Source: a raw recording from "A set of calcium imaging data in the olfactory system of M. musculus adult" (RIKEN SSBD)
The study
In vivo two-photon GCaMP imaging in adult mice of olfactory sensory neurons, their axon terminals in olfactory bulb glomeruli, and mitral/tufted (M/T) cells. It compares activity under different nasal airflow (natural breathing, artificial sniffing, continuous flow) and with odors at several dilutions.

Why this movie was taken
One trial of an odor-mixture series recorded with continuous or periodic (sniff-like) airflow. This one is labelled amyl acetate + valeraldehyde 1:100000 (proportions unknown), continuous airflow; the odor itself may be pulsed. The target is inferred to be M/T dendrites in glomeruli. Both panels show the same 509 x 24 µm strip, 0.66 µm per pixel. Top: GCaMP fluorescence (gray, brighter when calcium rises), lightly smoothed. Bottom: change relative to the mean of 41-46 s, blurred by 4 µm: black none, red +30%, yellow +80%, white +150% or more, blue -25%, cyan -50%. 188 frames, 0.106 s apart, each the mean of 3 scans, cover 41.0-60.8 s of a 315 s recording. Stimulus times are not recorded; the first of six odor presentations is inferred to start at about 48 s. No motion or bleaching correction; detector offset not subtracted.

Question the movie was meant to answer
Does calcium signal in this strip change around the odor presentation under continuous airflow, and if so where, when and in which direction?

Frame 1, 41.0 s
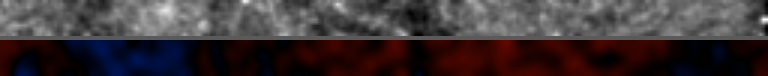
The strip probably crosses several glomeruli of the olfactory bulb, where mitral and tufted (M/T) cells spread their apical dendritic tufts. In the mouse, sensory neurons expressing one odorant receptor converge on each glomerulus and release glutamate onto these tufts. Depolarization and spikes then let calcium in, and GCaMP brightens. Periglomerular and short-axon cells, with granule cells deeper down, inhibit the M/T cells, so an odor can raise calcium in one glomerulus and lower it in another. Sniffing normally packages this input into bursts. Continuous airflow removes most of that rhythm, so the trial asks what a dilute amyl acetate and valeraldehyde mixture does without it.

The tissue is now at rest, about 7 s before the inferred first odor. GCaMP fills a mottled neuropil, as expected of interwoven dendrites, with darker gaps that may be unlabelled vessels or borders between glomeruli. Rest is not silence: one stretch about 70 µm wide, roughly a glomerulus, lies modestly below its 41–46 s mean, while much of the middle lies slightly above. Tufts sharing a glomerulus probably fluctuate together through spontaneous input and local coupling, although slight tissue movement could contribute. No odor response can be read from this frame.

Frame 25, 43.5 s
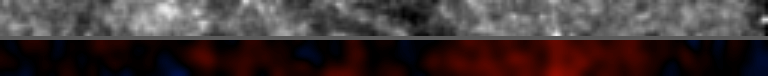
The M/T tufts are still fluctuating spontaneously, and different parts of the strip do so at different times. The roughly 70 µm stretch that sat below its mean at 41.0 s had climbed back by 42.0 s, rose to about 7–8% above it at 42.5–42.7 s, with its core slightly higher, and was back at its mean by 43.2 s. A broader domain farther along, beyond the dark gap, dipped at 41.4 s, rose by about 7% at 42.3–42.5 s, fell again, and is now up by 7–8%. Its parts do not always rise together: the stretch nearest the gap led at 42.3 s and the farther part at 43.1 s, so it may hold more than one glomerulus.

Brightening that is shared within a domain but out of step between domains suggests glomerulus-specific drive. A brightness change across the whole strip would not do this, and the tissue hardly shifts sideways, although a slight change of depth remains possible. In slices, external tufted cells burst intrinsically even with fast synaptic transmission blocked (PMC7304284), so similar bursts, or spontaneous sensory input, probably contribute. These swings set the level an odor response must exceed.

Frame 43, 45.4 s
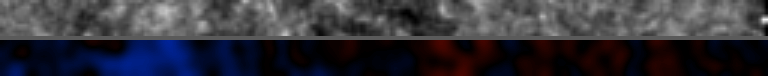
The M/T tufts are still active without odor, and calcium in one probable glomerulus swung up and then down within about a second. The brightest stretch, roughly 70 µm wide and the one followed earlier, rose together by 7–10% between 44.4 and 45.0 s, with a brief sag at 44.7 s. It neared its mean at 45.1 s and is now about 9% below it, with its bright core visibly faded. Tissue on its near side had risen first, by up to 9% at 44.2 s, while the tufts on its other side were slightly low at 44.5 s, so neighbouring domains are not in step.

Beyond the dark gap, the broad domain lost its elevation at 43.8 s, sank to 6–7% below its mean by 44.1 s, recovered to 5–6% above it at 44.6–44.7 s and dipped again at 45.1 s.

Such shared rises fit spontaneous bursts or residual sensory drive. The present low need not be inhibition: because the reference mean includes bursts, a quiet interval between them would also fall below it. A small change of depth remains possible.

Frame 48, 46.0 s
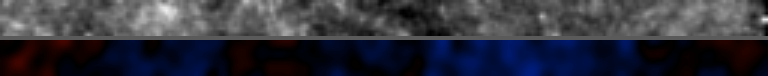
The M/T tufts of the probable glomerulus went through another brief swing, with no odor yet expected. Their calcium signal reached its low at 45.6 s, about 12% below the mean, climbed to about 9% above it by 45.8 s, and is now slightly below it again. Neighbouring tissue on the near side rose weakly with it, so the rise extended a little beyond the roughly 70 µm core. The broad domain beyond the dark gap did nearly the reverse: modestly raised until about 45.7 s, it fell as the first domain peaked and is now about 5–7% low.

Glomerulus-specific bursts could cause the rise, and inhibition between glomeruli through short-axon cells could favour such opposition, but the later shared low does not fit a strict see-saw. The fall took about 0.2 s, quick for calcium clearance but not beyond a fast GCaMP after a short burst. The tissue shows no sideways jump and neighbouring domains moved in opposite directions, so a change in neural drive is the simpler reading, although a slight change of depth with breathing or heartbeat is not excluded.

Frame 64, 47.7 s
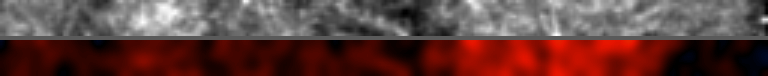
The M/T tufts beyond the dark gap are now brightening together, in repeated pulses that reach their strongest level so far at 47.7 s. This domain, about 160 µm wide, rose by about 11% at 46.5 s, fell near its mean by 46.8 s, rose by 12–14% at 47.1 s and dropped slightly below its mean by 47.5 s. It now stands about 20% up, with its farther half a little stronger. The far edge stays in nearly the same place each time, which suggests a glomerular border and weakens the earlier case for several independent glomeruli inside it.

The first glomerulus did not share the earlier pulses: it was slightly low at 46.8 and 47.1 s, and is up by about 9% now. The near end and the tissue next to the gap did share weakly in the 47.1 s pulse, by 5–8%. In companion trials with an artificial sniff every 0.6 s, the domain beyond the gap pulses with every sniff. Spacing near 0.6 s here could therefore reflect leftover rhythm in the nasal air as well as intrinsic tufted-cell bursting, though three pulses cannot prove a rhythm. Because odor onset is only inferred, the last rise could be early odor drive or simply a larger spontaneous pulse; whether it persists should help tell.

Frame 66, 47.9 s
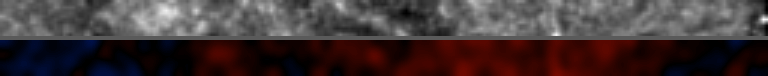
The M/T tufts beyond the dark gap did not hold their last rise. Their calcium signal fell from about 20% above the mean to about 16% at 47.8 s and 8–9% now, nearly evenly across the domain. This makes the rise look more like another brief pulse, as at 46.5 and 47.1 s, than the start of sustained odor drive, though a weak early response riding on these pulses is not excluded.

The fall was not confined to that domain. The first glomerulus slipped from about 9% up to its mean, and the near end dropped from about 6% up to 3% below its mean, most of the way already by 47.8 s. A drop shared this widely suggests less input to many glomeruli at once; the tissue did not slide sideways, but a small change of depth could look similar. Losing about half the elevation in 0.2 s is possible for a fast GCaMP after a short burst, although the variant is not stated.

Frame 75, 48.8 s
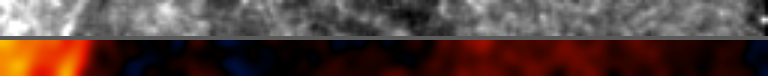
The M/T tufts at the near end of the strip are now responding strongly, most likely to the odor. Their calcium signal stayed close to or slightly below its mean through 48.6 s, reached about 15% above it at 48.7 s and averages about 50% now, far beyond any earlier swing there, none of which passed 10%. The rise stops at a sharp oblique border, about 56–60 µm in, lined by a bright process, and the next glomerulus stays near its mean. This fits one glomerulus, cut off by the field edge, whose receptor detects a mixture component. Sensory terminals would release glutamate onto its tufts together, and M/T spiking would admit calcium. Tissue texture elsewhere holds its place, so a focus shift is unlikely. The same territory also brightens strongly in both companion periodic-airflow trials, at 48.8 s in one and at 42.8 s in the other. That favours a stimulus over chance, though it shows that odor timing cannot be assumed equal between trials.

The broad domain beyond the dark gap fell 5–8% below its mean at 48.2–48.4 s, then recovered to about 10% above. That dip makes its 47.7 s rise unlikely to have begun a sustained odor response; the present rise is still within its spontaneous range.

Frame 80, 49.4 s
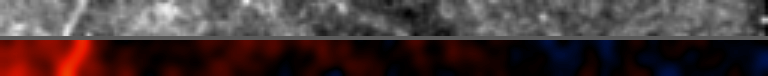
The responding M/T tufts at the near end have already spent most of their calcium rise. Their signal peaked about 70% above the mean at 49.0–49.1 s, with parts near 90%, then fell to about 30% at 49.3 s and 18% now. Just outside the border, tissue rose briefly by 7–11% at 49.3 s and is fading too, so the response was almost wholly confined. Such a fall suggests that firing stopped abruptly and the calcium was quickly cleared, perhaps because input ended or periglomerular inhibition followed. The bright process along the border peaked at nearly the same height but still holds about 35%; a thick dendrite would clear calcium more slowly, having less membrane per volume.

The event lasted only about half a second, which by itself could be a large spontaneous burst. In the companion trials this glomerulus also fires to a similar height and falls as fast, which keeps odor the likelier cause.

Beyond the dark gap, the broad domain fell from about 10% above its mean to about 5% below at 49.1–49.3 s and has recovered. The timing would fit inhibition recruited by the active glomerulus, but a similar dip occurred at 48.2–48.4 s, before that glomerulus fired.

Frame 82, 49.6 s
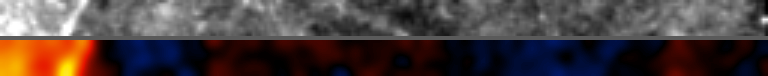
The M/T tufts at the near end are firing again, so the fall at 49.4 s was a pause rather than the end of their response. Calcium climbed from 18% above the mean to 27% at 49.5 s and about 50% now, while the bright border process reached about 65%. The rise fills the same territory and stops at the same border, as expected if one glomerulus's tufts share their drive. It returns about 0.6 s after the first rise, and both companion trials, where artificial sniffs come every 0.6 s, show the same pair of peaks at that spacing. That strengthens the odor interpretation. Pulsed odor delivery, leftover rhythm in the nasal air, intrinsic tufted-cell bursting or waxing periglomerular inhibition could all split the input this way.

Just across the border, the first glomerulus slipped from about 7% above its mean at 49.3 s to 3–4% below, with its core lower, as the near one rose. Lateral inhibition through short-axon cells could do this, but the dip is still within the spontaneous range. Beyond the dark gap, the farther half of the broad domain is about 4% low. The slightly raised tissue beyond it lies outside that domain's border, so it says nothing about how many glomeruli the domain holds.

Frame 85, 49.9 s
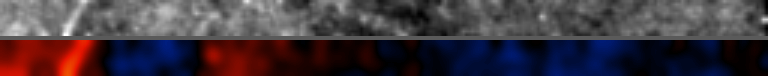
The near-end M/T tufts have ended a second, weaker burst. Their calcium held at about 50% above the mean through 49.7 s, then fell to 33% at 49.8 s and 18% now. The peaks, just over 0.6 s apart, suggest pulsed drive or pulsed firing. The smaller second peak could reflect adaptation or inhibition; two bursts alone cannot show a trend, but the second peak is also the smaller one in both companion trials. The border process again fades more slowly, still holding about 37%, which supports slower clearance in a thicker dendrite.

Just across the border, the first glomerulus has sunk a little further, to about 6% low, even as the active glomerulus quiets. Lingering lateral inhibition could explain this, but so could a spontaneous lull. Its neighbour, starting about 130 µm in, did the opposite, rising to about 13% by 49.8 s and now fading, so a second glomerular border lies between them.

Beyond the dark gap, the broad domain is about 5% low throughout, behaving as one territory at this moment.

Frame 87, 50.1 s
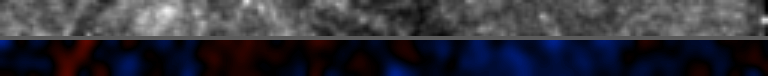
The near-end M/T tufts have now fallen quiet. Their calcium dropped from 18% above the mean to 6% at 50.0 s and to the mean now. The trough between the first two bursts, near 18%, never got this low, so any odor drive is not holding a steady plateau. The input may have paused or ended, or inhibition may have cut firing off. A third burst within the next few tenths of a second would support pulsing.

The border process roughly halved at each step, to about 8%, while the surrounding tufts lost about two thirds and then all of theirs. After the first burst too, it faded more slowly from nearly the same peak, so its lag is not just a matter of starting higher. Slower calcium clearance in a thicker dendrite remains the better explanation, although slightly longer firing would look similar.

Just across the border, the first glomerulus stayed about 5% low at 50.0 s and is now about 2% low, too small a change to call a recovery from inhibition.

Beyond the dark gap, the broad domain remains about 5% low in both halves, so this frame does not divide it into separate glomeruli.

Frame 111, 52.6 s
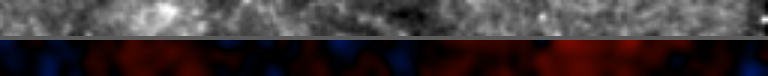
The first glomerulus, just across the border from the one that fired, has come through its longest low so far. Its calcium stayed below its mean from 49.5 to 51.0 s, averaging only about 4% low but without a break, and recovered by 51.1 s. In the companion trials its sniff-by-sniff rises collapse during the near-end response and return after it. Suppression by the active glomerulus, perhaps through short-axon cells, therefore now looks more likely than an ordinary lull, though here the low is shallow.

The near-end M/T tufts have not resumed strong firing. They sat about 5% below their mean at 50.5–51.0 s, rose only about 4% at 51.8 s, and are about 6% low now. The third burst proposed as support for pulsing did not appear, leaving two bursts followed by quiet: odor input may have been brief, or inhibition or adaptation may have ended the response.

Elsewhere, spontaneous-sized swings continue. The neighbour beyond the first glomerulus rose again, by about 10%, at 50.6 s. The domain beyond the dark gap rose at 50.5–50.9 s, most strongly near the gap, fell by 7–10% at 51.3–51.4 s as the first glomerulus rose by about 8%, then rose to 10–12% at 52.1 s. Both are up now, so opposition between them is not strict, and the farther part of the domain leads, which favours subdivisions within it.

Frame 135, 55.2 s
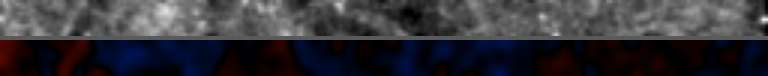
The M/T tufts are back to spontaneous-sized swings, and no large odor-like burst has returned. The near-end glomerulus that fired twice stayed within about 6% of its mean. It is about 2% up now, slightly more at the field edge and along the border process. Both earlier bursts filled the whole territory, so this is no more than local dendritic activity or noise.

The first glomerulus was the most active: calcium rose by about 9% at 52.9 s and 11–12% at 53.2–53.3 s, its strongest swing so far, then declined to its mean by 54.0 s and to 6% below it at 54.6 s. It is about 4% low now. A spontaneous burst followed by fading drive could explain this; a rebound after its earlier low is possible but came about two seconds later.

Beyond the dark gap, the domain rose and fell several times, peaking 9–11% up at 54.0 s across its whole width. Another rise began nearest the gap at 54.6 s and had spread to the farther half by 54.8 s, at 6–9%, before the domain returned near its mean by 55.2 s. Subdivisions sharing intermittent input, with slightly different timing, would reconcile these patterns better than one uniform glomerulus.

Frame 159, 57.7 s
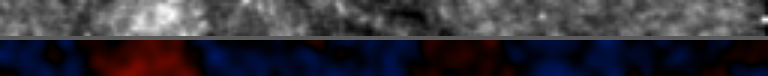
The M/T tufts of the first glomerulus are now brightening as a unit, with calcium about 8% above the mean across roughly 70 µm. They had shown a similar rise, of about 9%, at 56.6 s, then sank about 7% below the mean by 57.4–57.5 s. Most of the present rise came within the last 0.1–0.2 s. Both flanking territories are 3–4% low, and the near-side limit lies close to the border where the earlier large bursts stopped. That supports separate glomerular units, but this rise matches the pre-odor pulses and is probably spontaneous.

The near-end elevation at 55.2 s was gone by 55.4 s, so no burst followed it.

Beyond the dark gap, the domain dipped by up to 8% at 55.4–55.6 s, strongest near the gap, and then its farther half rose by about 8% at 55.9 s while the part nearest the gap stayed at its mean. At 57.2 s the order reversed, with 14% nearest the gap and 6% farther along. Two partly independent subdivisions would explain this better than one uniform glomerulus. The tissue hardly moves sideways, so sliding of the gap's edge is unlikely to cause these swings.

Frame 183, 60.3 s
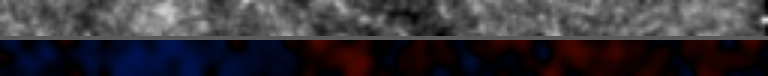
The M/T tufts next to the first glomerulus now show themselves as a separate unit. Their calcium pulsed twice, to about 14% at 59.3 s and 12% at 59.8 s, across roughly 135 to 205 µm in. The first glomerulus rose only about 6%, at 59.4 s, and was back at its mean during the second pulse. Both are slightly low now, by about 5% in the first and 2% in its neighbour. The unshared second pulse supports the border suggested at 49.9 s. Each glomerulus probably has its own sensory axons and tufted-cell bursts, with some shared input; the present joint low is small enough to be ordinary fluctuation.

Beyond the dark gap, calcium rose by 6–8% at 58.5 s and peaked at 58.9–59.0 s, about 12% nearest the gap and 7–8% farther along, before fading and rising again by 7–8% at 60.0 s. The 59.0 s peak came ahead of the first two territories, so their swings are not simply simultaneous.

The near-end glomerulus stayed quiet or slightly low. Its double burst at 48.8–49.9 s remains the only clear candidate for an odor-evoked rise; later rises stay within, or only slightly above, the pre-odor range of their own territories.

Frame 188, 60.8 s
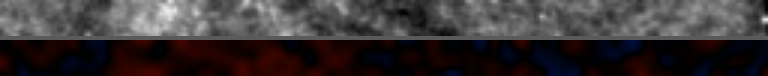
The M/T tufts of the first glomerulus and its neighbour recovered from their slight shared low with only spontaneous-sized activity. Calcium in both climbed from 2–5% below the mean to about the mean by 60.5–60.6 s, and they now stand only 3–4% up. Changes this small cannot separate shared input from chance, and the 4–5% dip and return in the first glomerulus around 60.7 s is also near the limit of what can be read. Beyond the dark gap, the farther half was about 4% up at 60.4 s and has returned to its mean.

The near-end glomerulus stays near its mean, about 11 s after its double burst. That burst therefore remains the one clear departure from rest: a brief rise in one glomerulus soon after the inferred odor onset, followed by no later rise above 7%. The low in the first glomerulus at 49.5–51.0 s is the best candidate for suppression, too shallow to prove here alone. Both companion trials with the same two odors repeat the double rise in this glomerulus and a loss of activity in the first one, so an odor response is likely. Without recorded valve timing or a blank trial, it is not proven.

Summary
Mitral and tufted (M/T) cells collect sensory input through dendritic tufts in glomeruli. Each mouse glomerulus receives axons from neurons sharing one odorant receptor, and local interneurons shape the tufts' firing. GCaMP reports the calcium that enters with this activity.

From 41 to 48.6 s, the tufts were never silent. Glomerulus-sized territories rose and fell by about 5–20%, often out of step. The domain beyond the dark gap pulsed at 46.5, 47.1 and 47.7 s.

From 48.7 s the glomerulus at the near end, cut off by the field edge, brightened sharply within its border. Calcium peaked about 70% above its mean at 49.0–49.1 s, fell to 18% by 49.4 s, rose again to about 50% at 49.6–49.7 s and returned to baseline by 50.1 s. Odor-driven glutamate release from sensory terminals probably caused this. The glomerulus across the border stayed slightly low from 49.5 to 51.0 s.

Afterwards only small swings, up to about 14%, were seen through 60.8 s.

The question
Yes, in one place clearly. Calcium changed near the inferred odor onset of 48 s: one near-end glomerulus, occupying about the first 60 µm, rose strongly at 48.8–49.1 s and again at 49.6–49.7 s. Both peaks far exceed every pre-odor swing, the largest being about 20% at 47.7 s beyond the gap and under 10% in that glomerulus. Its neighbour from about 60 to 130 µm showed a weak, 1.5 s low, averaging 4%, that may be suppression. Other territories cannot be separated from rest. Both companion periodic-airflow trials show the same double rise, to 63–69% and then 50–55%, in one case starting at 48.8 s and in the other at 42.8 s. An odor response is therefore likely, but without valve timing or a blank trial it is not proven. Continuous airflow left the odor peaks about as large and removed most of the 0.6 s sniff rhythm that dominates the ongoing signal in the companions.

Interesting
1. The near-end M/T tufts fired in two bursts about 0.6 s apart despite continuous airflow, the same spacing as with artificial sniffs. No matching rhythm dominates the other tufts here, so pulsed odor delivery or intrinsic tufted-cell bursting may be likelier than residual breathing. Record valve, nasal pressure and sensory-terminal calcium together over repeated presentations, then block GABA receptors.

2. Resting activity was shared within territories but often out of step between them, with borders near 60, 130 and 205 µm and a domain from 280 to 440 µm. I am fairly confident this is glomerular, because the tissue hardly shifted sideways. In awake mice, resting glomerular activity depends partly on endogenous and airflow-evoked sensory firing (PMC13116878), so compare open and closed nostrils, adding a calcium-insensitive marker to exclude depth changes.

3. The first glomerulus stayed low from 49.5 to 51.0 s, and in both companions its sniff-locked rises vanished while the near-end glomerulus responded. Short-axon cells link many glomeruli and release GABA (PMC7304284), so they could sharpen contrast between neighbours. Suppression by the odor is moderately likely, but the circuit is not shown. Average odor-aligned trials, then stimulate the near-end glomerulus alone with and without short-axon cells silenced.

